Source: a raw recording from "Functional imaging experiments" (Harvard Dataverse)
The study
Two-photon imaging of one mushroom body output neuron type (MBON03, MBON04 or MBON22) in 27 head-fixed adult female Drosophila on an air-supported ball. Each has five 5-minute trials (alone, before, during, after-1h, after-2h). Flies were single-housed, group-housed, or single-housed and never given a second fly (inferred from file labels).

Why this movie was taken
It is epoch 2 of 5 (file label "before"), about 7 min after epoch 1 began, from a single-housed fly never given a second fly; this fly's epoch 1 is its control. MBON03 (MBON-beta'2mp) neurites express GCaMP6s and tdTomato. Three panels show one field. Top, green: GCaMP6s (calcium). Middle: GCaMP6s dF/F, black (0 or less) through purple and orange to pale yellow (1.5 or more); F0 is each pixel's 20th percentile, with dim pixels damped. Bottom, magenta: tdTomato, calcium-insensitive structural marker. Single plane, 0.311 µm/pixel, orientation unknown; 300 frames 1.00 s apart, 0 to 300.6 s, each a mean of 8 raw frames. Aligned and smoothed; edges exposed by alignment are filled by reflection. Focal drift, deformation and bleaching are uncorrected, so changes shared with tdTomato may not be calcium. The authors excluded the first minute because laser onset appeared to affect fluorescence. No timed stimulus; walking is not shown.

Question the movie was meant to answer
Does MBON03 calcium signal change over five minutes in a fly that is alone, when and where, and is any change separable from changes in tdTomato?

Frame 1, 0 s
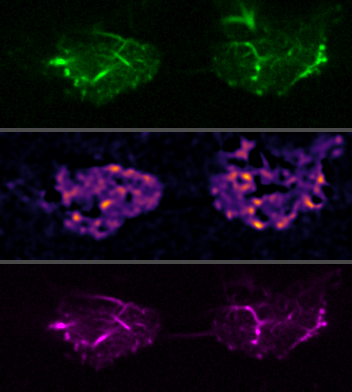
MBON03 is a glutamatergic mushroom body output neuron with one cell per hemisphere (PMC4273436), and each cell sends its dendrites into the β'2mp compartment of the opposite side (PMC4273437). The two leaf-shaped arbors flanking the midline are therefore probably the dendritic fields of two cells, each with its soma on the other side. From other work, Kenyon cells excite these dendrites, while dopaminergic neurons innervating the same compartment adjust those synapses with experience and internal state; activating the group of output neurons that includes MBON03 drives avoidance (PMC4416108). With no companion and no timed stimulus, this trial probes spontaneous activity and slow drift in state.

Each arbor has a few thick neurites feeding a fine mesh, with bead-like swellings along the outer borders, all labelled by both GCaMP6s and tdTomato. A thin process crosses between the sides, clear in tdTomato but barely visible in GCaMP6s, and is probably the neurite by which MBON03 reaches its contralateral dendrites. A branched structure beside one arbor is bright in GCaMP6s yet faint in tdTomato; it could be a different cell with different reporter expression, or a process with high resting calcium.

Both arbors start modestly above their own low baseline. The dF/F is patchy through the fine mesh, peaks at scattered spots, and sits near zero along several thick neurites. This could reflect calcium in fine dendrites, but laser onset, small shifts in focus and the percentile baseline could also produce it, so one frame cannot establish activity.

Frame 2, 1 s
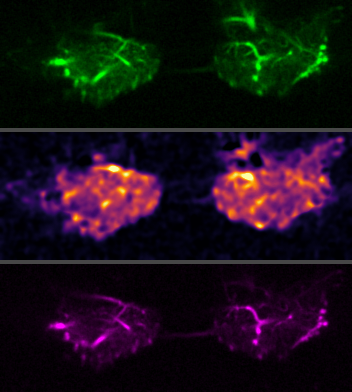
GCaMP6s fluorescence jumps in the MBON03 arbors on both sides within this one second, probably as a response to the start of laser scanning. GCaMP6s dF/F climbs across nearly the whole mesh of each arbor, roughly doubling, and fills in several thick neurites that were near zero, while tdTomato shows no comparable overall brightening. That mismatch makes focus alone an unlikely cause. However, some fine branches beside one arbor change appearance in tdTomato, so a slight tissue shift may explain part of the local pattern, including the hottest spots on the borders near the thick neurites.

The same one-second jump opens three other trials of this fly, taken before and after this one. Its locking to scan onset argues against chance spontaneous activity. The light could excite the two cells through a shared input, such as arousal or visual drive reaching Kenyon cells, or it could alter GCaMP6s itself.

The crossing neurite also becomes faintly visible in GCaMP6s and gains on tdTomato, consistent with calcium beginning to rise there.

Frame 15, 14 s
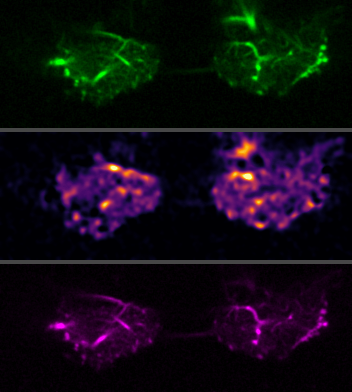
MBON03's onset response stays high on both sides for several seconds, then ebbs slowly. GCaMP6s dF/F remains near its peak through the mesh until about 5 s and is still raised across both meshes at 14 s, at roughly half its peak. The partner of the arbor beside the branched structure loses more. tdTomato falls by less than a tenth over this time, so bleaching or focal drift explains little of the decline. GCaMP6s usually clears within a second or two, so this slow decay suggests waning drive, such as weakening Kenyon cell input or arousal settling after the laser came on, although slow recovery of the indicator from laser onset remains possible.

The crossing neurite keeps gaining GCaMP6s relative to tdTomato until 5 to 12 s, after both arbors have passed their peak, and then declines. That favours a delayed calcium signal in the commissure. The pattern briefly smooths and shifts near 5 s, probably from tissue movement.

Hot spots persist at fixed sites as the mesh dims, so they may partly reflect focus relative to each pixel's baseline. The branched structure stays raised while the arbors fall, consistent with a separate cell or a focus change.

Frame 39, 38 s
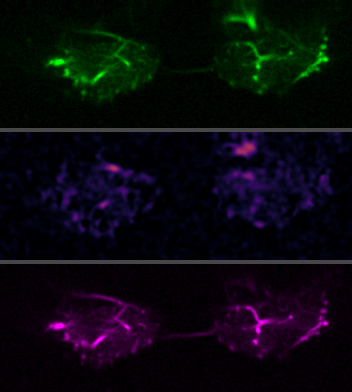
MBON03 probably has a second calcium rise within this interval, riding on the slow decay of the onset response, then settles close to its baseline on both sides. Around 22 to 24 s GCaMP6s dF/F rises by about 0.15 in both arbors, to a higher level in the one beside the branched structure, where a long oblique process also appears. tdTomato shows no comparable overall brightening, but the pattern smooths as it did near 5 s, so tissue movement may contribute and could itself accompany a bout of fly motion.

The rise fades over the next 10 to 15 s. One arbor is nearly quiet by 34 s while its partner stays raised a few seconds longer, so the two sides share timing but not size or duration. As the arbors probably belong to two different cells, unequal input to each could explain that, or a tilted focal shift. tdTomato arbors stay visible at 38 s, arguing against bleaching or lost focus as the main cause.

The crossing neurite barely gains on tdTomato during this rise and continues its decline. The branched structure now dims too, weakening the case for independent activity there. Laser onset remains a likely influence on the whole decline.

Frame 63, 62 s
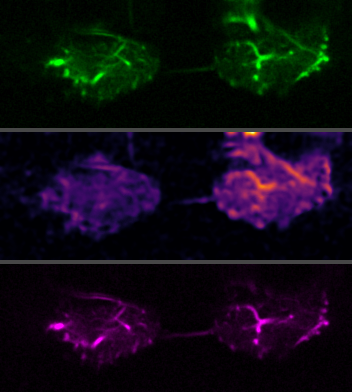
MBON03 probably has two further calcium rises in this interval: a small one near 52 s and a larger one at 62 s, the latter about twice as strong in the arbor beside the branched structure. Both arbors are almost quiet at 46 to 49 s. The smaller rise fills both meshes smoothly at 52 s with nearly equal size, turns patchier by 54 s, when it is stronger in the opposite arbor, and mostly subsides by 58 s. At 54 s several thick neurites sit near zero while hot spots return at their earlier fixed sites, so focus shapes that pattern.

From 60 s GCaMP6s dF/F fills the thick neurites, mesh and border swellings of the more active arbor, and rises modestly in its partner. tdTomato changes by only a few percent, favoring calcium. The side bias repeats that near 22 s, perhaps because the two cells receive unequal input. The oblique process brightens with the arbors; it carries hardly any tdTomato, so it may be active, but movement cannot be excluded there. The branched structure also changes shape, so tissue movement probably alters part of the pattern.

The crossing neurite gains on tdTomato with the 62 s rise but not with the one at 52 s, suggesting that only stronger arbor activity shows there. The 62 s rise peaks just after the excluded minute, making laser onset a less likely sole cause.

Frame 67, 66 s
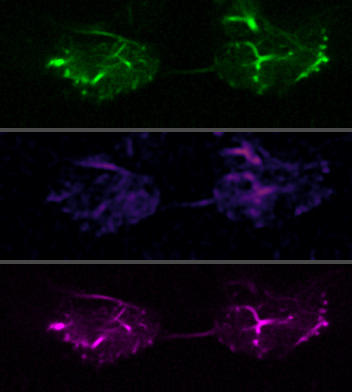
MBON03 calcium probably falls quickly on both sides, so the rise near 62 s was a brief event. GCaMP6s dF/F in the more active arbor stays high at 63 s, weakens at 64 s, and is low through most of the mesh by 66 s, while the partner's smaller rise also wanes. tdTomato arbors do not dim to match. The fall is faster than the 10 to 15 s decay after 22 s and close to GCaMP6s's own clearance, suggesting that the input ended fairly abruptly.

Residual dF/F along the forked thick neurite could be lingering calcium. The long neurite bordering the partner arbor also stays raised, but it sharpens in tdTomato, so focus probably contributes there. The oblique process fades with the arbors as the branched structure changes shape.

The crossing neurite flickers in dF/F because it moves in and out of focus. Measured against its own tdTomato, its GCaMP6s is highest near 65 s, two to three seconds after the arbors peaked, and is falling by 66 s. This supports calcium that reaches the commissure late and clears later than in the fine dendrites.

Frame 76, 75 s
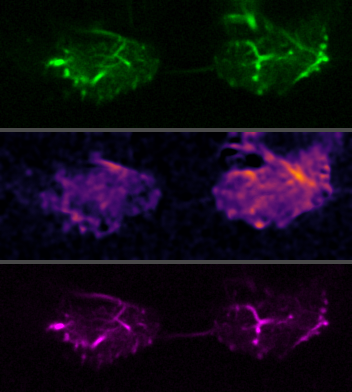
MBON03 calcium probably falls quiet on both sides, then rises again abruptly at 75 s. GCaMP6s dF/F shrinks to scattered fixed spots by 68 to 69 s and is near baseline by 70 to 73 s. At 74 s it is only patchily raised, mainly toward the outer side of the arbor beside the branched structure. About a second later it fills the mesh and thick neurites of that arbor, and its partner rises about half as much. tdTomato rises by only about a tenth, favoring calcium over focus for the broad rise.

The branched structure shifts by 74 s, leaving dark gaps in dF/F, so some tissue movement seems to accompany the start of the main rise. The oblique process brightens along with the arbor. A bout of fly movement or arousal could drive both, though walking is not shown. The recurring side bias may reflect unequal input to the two cells or a tilted shift.

The crossing neurite has only begun to gain on its tdTomato by 75 s, so its near-zero dF/F fits a commissural signal that starts after the dendrites rather than one that is absent.

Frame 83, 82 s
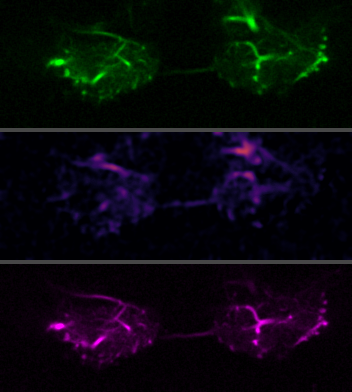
MBON03 probably sustains this calcium rise for about 3 to 4 s, then returns close to baseline on both sides by 82 s. GCaMP6s dF/F in the arbor beside the branched structure stays high from 76 to 79 s, while its partner climbs more gradually and is strongest at 77 to 78 s. The side bias narrows, so the two cells may receive overlapping drive with different time courses. Both meshes weaken by 80 s, and tdTomato shows no matching rise or loss, favoring calcium for the broad event. The fall resembles the one after 62 s, consistent with input ending and GCaMP6s clearing.

Focus probably shapes the finer pattern. The bend of the forked neurite and the branched structure remain intense at 80 to 81 s over a patchy, fading mesh, then dim sharply within a second.

The crossing neurite also slips out of focus near 81 s, which is why its dF/F vanishes and returns. Relative to its tdTomato, its GCaMP6s peaks at 78 s and is still high at 82 s when the arbors are quiet, so commissural calcium probably lags and outlasts that in the dendrites.

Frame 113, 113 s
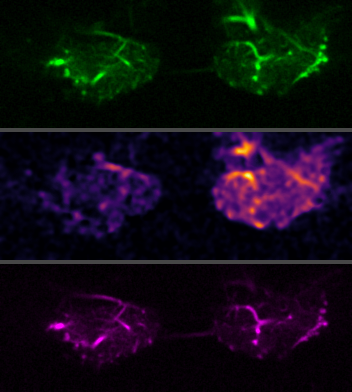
MBON03 probably has another modest two-sided calcium rise from 84 to 91 s, falls to its quietest state so far, then rises strongly by 113 s beside the branched structure. The partner arbor peaks first, at about 85 s, and the arbor beside the branched structure at 87 to 90 s, where it stays up longer. At 87 s the branched structure and border swellings look streaked, so tissue movement distorts the detail. By 92 s both arbors are weak. At 98, 103 and 108 s they sit at or below baseline while tdTomato keeps its structure, consistent with low excitatory drive rather than lost focus. This shows that recovery at 82 s was only partial.

From 109 to 112 s both meshes fill together and almost evenly. Between 112 and 113 s the arbor beside the branched structure then nearly doubles, while its partner stays level and patchy. tdTomato does not brighten to match, favoring calcium and perhaps an extra input reaching only one of the two cells. The oblique process and branched structure also brighten, and neither carries enough tdTomato to rule out focus.

The crossing neurite has barely begun to rise against its tdTomato at 113 s, consistent with the delay seen in earlier episodes.

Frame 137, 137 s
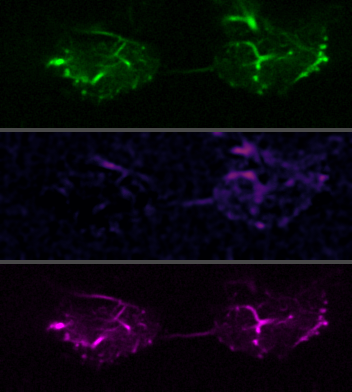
MBON03 calcium probably fluctuates through repeated episodes, then drains away by 137 s, fully in one arbor but only partly in the one beside the branched structure. GCaMP6s dF/F stays high in that arbor to 118 s, about three times its partner's level, breaks into patches by 121 s, and rises across both meshes at 124 to 127 s. It subsides by 129 s and rises again at 133 to 134 s. The arbors are more evenly matched at 125 and 133 s than at 113 s, so any shared drive is not always biased to one side. tdTomato shows no comparable swings, favoring calcium for the broad rises and waning input for the final fall.

At 133 s the branched structure shifts and the border swellings light up while the forked neurite's bend weakens, so tissue movement reshapes that episode.

The crossing neurite gains strongly on its tdTomato from 114 s, peaks at 117 to 118 s and again near 125 to 127 s, and by 137 s has fallen to about a third of those levels. It therefore follows the arbors a few seconds late, favoring calcium in the commissure; its visible dF/F at 137 s owes much to sharper focus.

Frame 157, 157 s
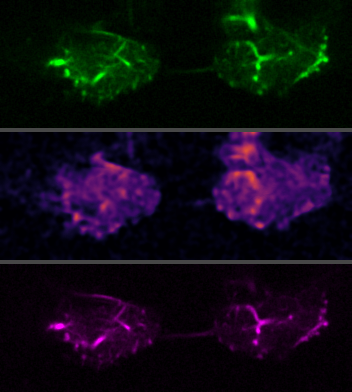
MBON03 probably falls as quiet by 145 to 147 s as it was near 100 s, then rises again on both sides within about 3 s and keeps building to 157 s. In the arbor beside the branched structure GCaMP6s dF/F drains away gradually, several seconds behind its partner, and even the fixed hot spots nearly vanish while tdTomato holds steady, consistent with excitatory drive staying low for several seconds.

The new rise begins at 148 s and fills both meshes by 150 s. The oblique process is strongest and the forked neurite's bend weak, a pattern that reverses by 157 s, so tissue movement probably accompanies the onset. By 157 s both arbors are broadly raised and fairly even while tdTomato is, if anything, slightly dimmer than at 150 s, favoring calcium and shared drive, perhaps linked to arousal.

The branched structure fades and recovers with the arbors, which weakens the case for an independent cell. Its faint tdTomato signal varies in step and may be spill-over from GCaMP6s, so focus cannot be excluded there. The crossing neurite is still at its floor at 148 to 151 s and then climbs against its tdTomato to a high level by 157 s, again behind the arbors.

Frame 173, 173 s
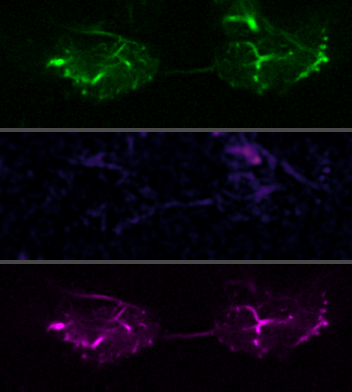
MBON03 calcium probably stays high on both sides until about 169 s, an active stretch of more than 20 s that rivals the one from 110 to 136 s, then drops close to baseline by 173 to 174 s. The arbor beside the branched structure holds near its maximum from 158 to 164 s. Its partner dips near 162 s and recovers by 165 s, so drive to the two cells can diverge during a shared episode. tdTomato arbors hold nearly steady through the final fall, favoring calcium over focus or bleaching. Prolonged, fluctuating Kenyon cell or arousal-related drive that then wanes over a few seconds would fit this course.

Tissue movement probably shapes the detail: hot spots sharpen into a pitted pattern at 160 s, while at 165 s the mesh smooths and the oblique process intensifies.

The crossing neurite looks strongest in dF/F at 165 s because it is also in better focus. Against its tdTomato its GCaMP6s peaks near 161 to 163 s and is mostly gone by 173 s, in keeping with commissural calcium that follows the arbors. The branched structure stays raised at 173 s, so its link to the arbors is looser than it seemed at 157 s.

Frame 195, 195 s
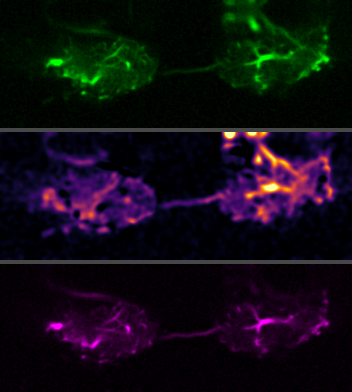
MBON03 probably passes through repeated moderate calcium rises for nearly 20 s, then has a strong two-sided rise by 195 s. GCaMP6s dF/F recovers faintly in both meshes by 177 s, peaks evenly in both at 178 to 180 s, weakens, and rises again at 186 s, mainly beside the branched structure, before falling by 190 s. tdTomato has lost about a fifth of its brightness since the first minute, probably through bleaching, so dF/F against a fixed baseline understates these later rises; relative to tdTomato the 186 s peak matches the one at 62 s. Intermittent Kenyon cell input would fit this course.

Between 191 and 195 s, dF/F climbs across both arbors, more beside the branched structure. tdTomato brightens far less than GCaMP6s, favoring calcium. Yet the forked neurite loses its curved bend in tdTomato, the branched structure breaks into displaced pieces, and dark gaps open in the partner arbor, so this is one of the clearest tissue displacements so far. The near-saturated limb of the forked neurite is therefore a poor measure of calcium. A movement bout with arousal could explain both displacement and calcium rise.

The crossing neurite is only starting to gain on its tdTomato, as expected if it trails the arbors.

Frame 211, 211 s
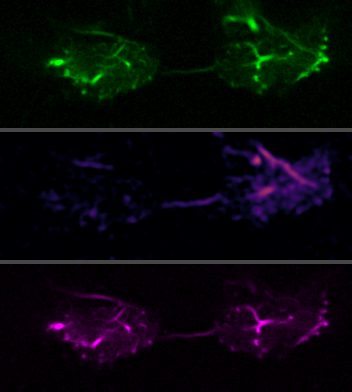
MBON03 calcium probably stays high on both sides for about 12 s after the displacement, then drops, first in one arbor and then in the one beside the branched structure. By 198 s the forked neurite has regained its bend in tdTomato and the near-saturated limb has faded, so displacement had inflated that spot. The mesh tells a different story: relative to tdTomato, the arbor beside the branched structure stays close to its 195 s level through 209 s, so most of that rise was calcium.

The partner arbor dips at 197 to 199 s, and both meshes then fill smoothly by 200 to 203 s while tdTomato holds nearly steady. This is clean evidence for calcium, perhaps sustained by Kenyon cell input or lingering arousal after a movement bout. The partner drains from 207 s and is low by 211 s, while its counterpart turns down only after 210 s and keeps patchy signal around the forked neurite and oblique process. The two cells thus lose drive, or clear calcium, a few seconds apart.

The crossing neurite is brightest against its tdTomato near 205 s and still raised at 211 s after the partner mesh fades, consistent with the late-running commissural calcium of earlier episodes.

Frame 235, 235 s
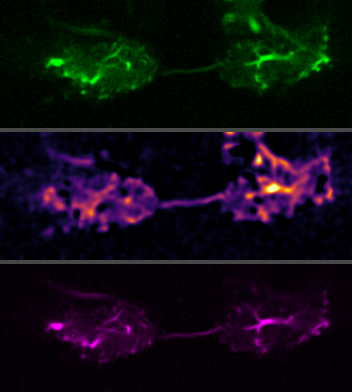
MBON03 probably reaches a low near 214 to 218 s, passes through a modest two-sided calcium rise at 219 to 225 s, quiets in one arbor by 227 s, then rises strongly on both sides by 235 s. GCaMP6s dF/F is patchy around 219 s and weaker but more even across both meshes at 223 s. The arbor beside the branched structure never returns fully to baseline and rebounds first, at 229 s; its partner joins at 231 to 232 s. Both then climb to 235 s, while tdTomato meshes brighten only slightly. Brief drive, a lull and renewed Kenyon cell or arousal-related input, reaching one cell slightly before the other, would fit this course.

Tissue displacement of a few tenths of a micrometre accompanies the last rise: the forked neurite loses its bend in tdTomato, the branched structure shifts and dark gaps open. A similar displaced pattern at 219 s carried much lower dF/F, so displacement alone probably does not set the intensity at 235 s. The brightest limb remains a poor calcium measure.

The crossing neurite reaches its floor against tdTomato at 218 to 221 s, a few seconds after the arbors, and is high again by 232 to 235 s, in keeping with delayed commissural calcium.

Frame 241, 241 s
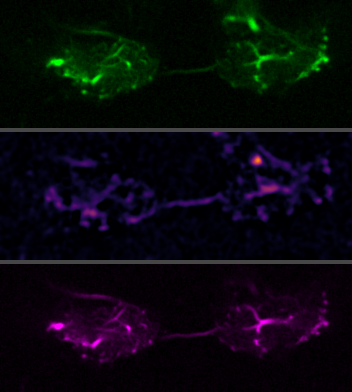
MBON03 calcium probably drains from both arbors over about 6 s, to roughly half of its peak by 241 s. GCaMP6s dF/F falls steadily from 236 s. The partner arbor is weak by 239 s, while the one beside the branched structure keeps a faint mesh to about 240 s, perhaps because it started higher. By 241 s the mesh looks nearly dark in dF/F, but tdTomato has itself lost about a quarter of its brightness since the start, probably through bleaching, so the fixed baseline exaggerates how quiet the cells are. tdTomato arbors dim far less than GCaMP6s during this fall, favoring waning excitatory drive plus GCaMP6s clearance over lost focus.

Tissue displacement relaxes in parallel: dark gaps close by 238 s, and the forked neurite has its bend back by 241 s. At 238 s both meshes are smoothly raised with few gaps, supporting real calcium beneath the distorted pattern at 235 s. Movement and drive ebbing together would fit a fading bout of activity or arousal.

The forked neurite's limb and one spot in the branched structure stay raised, as lingering calcium or residual focal offset. The crossing neurite holds its GCaMP6s against tdTomato until about 240 s and then begins to fall, so commissural calcium again outlasts the peak in the mesh.

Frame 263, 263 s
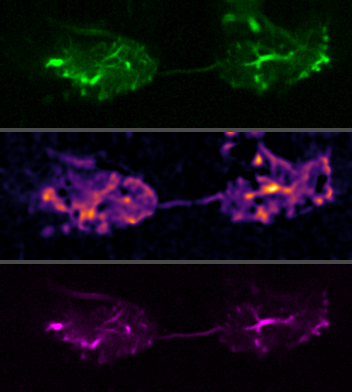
MBON03 probably has a calcium rise that starts on one side, falls to one of its quietest states, then rises strongly and almost evenly on both sides by 263 s. GCaMP6s dF/F spreads faintly through the partner arbor at 244 to 245 s and strengthens by 248 s, while the arbor beside the branched structure keeps falling until 247 s; that arbor then climbs within about 3 s, equals its partner at 250 s and is the stronger by 252 s. Drive to the two cells can therefore be staggered, perhaps through unequal Kenyon cell input, although a tilted focal shift remains possible.

Both meshes are near baseline from 257 to 261 s with tdTomato intact, consistent with input ending. The new rise fills both within 2 s, again slightly earlier in the partner arbor, and tdTomato brightens by only about a tenth, favoring calcium and shared drive. Dark gaps and the weakened bend of the forked neurite again suggest accompanying tissue movement, so single hot spots are unreliable.

The crossing neurite peaks against its tdTomato at 252 to 256 s, a few seconds after the first rise, and has only partly risen by 263 s. Its weak dF/F now fits a delayed commissural signal, not a missing one.

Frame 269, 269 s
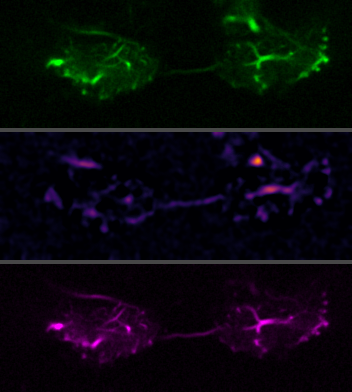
MBON03 probably holds this two-sided calcium rise until about 264 s, then loses most of it from both arbors together over roughly 5 s. GCaMP6s dF/F drops clearly by 265 and 266 s, lingers as a smooth, faint mesh at 267 s, and is low through most fine dendrites by 269 s. Measured against tdTomato, about a quarter of the rise remains in one arbor and two fifths beside the branched structure. tdTomato keeps its structure, so lost focus or bleaching is unlikely to explain the fall. The nearly parallel decline supports drive shared by the two cells, and its pace resembles 235 to 241 s, fitting input that wanes over a few seconds plus GCaMP6s clearance.

Dark gaps close partly and the forked neurite regains its bend, so tissue movement again seems to relax alongside calcium. The forked limb, a spot in the branched structure and the long neurite bordering the partner arbor stay raised; the long neurite also sharpens in tdTomato, implicating focus.

The crossing neurite keeps gaining on its tdTomato until 267 s while the arbors fall, then declines by 269 s. It peaks about 3 to 4 s after the arbors, as expected of delayed commissural calcium and not of loose coupling.

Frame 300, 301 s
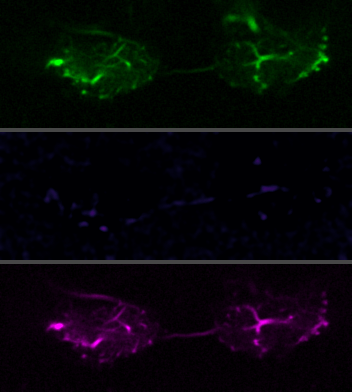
MBON03 calcium probably falls to baseline on both sides by 274 s, stays there until about 285 s, then rises once more in both arbors before ending the trial near quiet. At 286 s GCaMP6s dF/F rises in the outer part of each arbor, while the inner half of the arbor beside the branched structure stays dark. The oblique process and the branched structure's edge light up too, so tissue movement shapes this pattern. By 288 s a smooth signal spans both meshes. It looks faint because tdTomato, and probably GCaMP6s, have dimmed by about a quarter to a third since the start; relative to tdTomato it is a moderate rise, equal on both sides. The partner arbor then fades over several seconds, while the one beside the branched structure stays raised until about 296 s, so the two cells again differ in duration. By 301 s both are low, though not as low as at 279 s.

tdTomato keeps its structure throughout, favoring low excitatory drive at the end over lost focus. A spot in the branched structure is bright at 279 s with quiet arbors, so it is not a reliable readout of MBON03 arbor calcium. The crossing neurite rises only from about 289 s and is declining at 301 s.

Across five minutes alone, MBON03 probably shows recurring, mostly two-sided episodes separated by returns toward baseline, not a steady climb, and the crossing neurite follows them about 2 s late. Their cause remains unresolved.

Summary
MBON03 probably collects Kenyon cell input in β'2 dendrites on both sides of the brain, each arbor belonging to the cell of the opposite hemisphere (PMC4273437); from other work dopaminergic neurons adjust those synapses with experience and state. The first rise, within one second of scan start and decaying over some 40 s, recurs at the start of three other trials of this fly and is probably a response to the laser. Afterwards MBON03 probably produced recurring calcium episodes lasting seconds to more than 20 s. GCaMP6s relative to tdTomato rose near 22, 52, 62, 77, 85-90, 113-119, 125, 133, 150-169, 179, 186, 195-210, 220, 235, 250, 263 and 287-295 s. The arbors fell to a similar floor around 46-49, 70-73, 98-108, 145-147, 257-261 and 273-285 s, and were low again at 301 s. The two arbors rose and fell together (correlation about 0.86), but the one beside the branched structure was often stronger, and sometimes one side led or lasted longer. Falls took about 4 to 15 s, usually slower than GCaMP6s clearance, suggesting that excitatory drive waned gradually. The crossing neurite followed the arbors by about 2 s.

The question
The movie largely answers this. MBON03 calcium very probably changes while the fly is alone, as repeated episodes in both meshes rather than a steady climb. At 73-77 and 108-114 s GCaMP6s in the stronger mesh roughly doubled while tdTomato rose only about a tenth, possibly through spill-over from GCaMP6s. Over the trial tdTomato dimmed by a quarter to a third, so dF/F understates late episodes such as 287-295 s; the ratio to tdTomato returns to a similar floor throughout, so there is little slow trend after the first minute. Local detail is less separable: at 235 s tdTomato shows displaced neurites, so the brightest limb is unreliable. The branched structure and oblique process carry too little tdTomato of their own to be judged. The first minute is confounded by laser onset. One fly, without walking data, cannot identify the cause.

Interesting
1. The two arbors share timing but not always size or onset: at 113-119 s one is about three times its partner, at 244-250 s the partner leads by a few seconds, and at 263 s they match. This could mean common drive to two cells with unequal local input or modulation. I am confident in the shared timing and moderately so in the asymmetry; the same arbor is also the stronger in three other trials, which could include a fixed focal or baseline bias. Volumetric imaging with ratio traces for each side would test it.

2. Calcium rises sometimes coincide with tissue displacement of under half a micrometre, as at 195, 235 and 263 s, but across the trial the association is weak (correlation about 0.2). MBON03 may follow movement or arousal, as other mushroom body neurons do during walking (PMC10168698), but most of the calcium variation is not explained by displacement. Confidence is low to moderate. Aligning traces with ball rotation and imaging calcium-insensitive GFP with tdTomato would test this.

3. Measured against its own tdTomato, the crossing neurite follows arbor calcium with a delay of about 2 s (correlation about 0.84), and related crossing processes in three other trials follow with delays of 0 to 2 s. Calcium probably reaches the commissure and clears more slowly there, perhaps because the thin neurite admits calcium only during strong dendritic activity. Confidence is moderate: the neurite is thin and drifts in focus. Fast volumetric imaging of commissure, dendrites and axons, with single-cell labelling, would help.

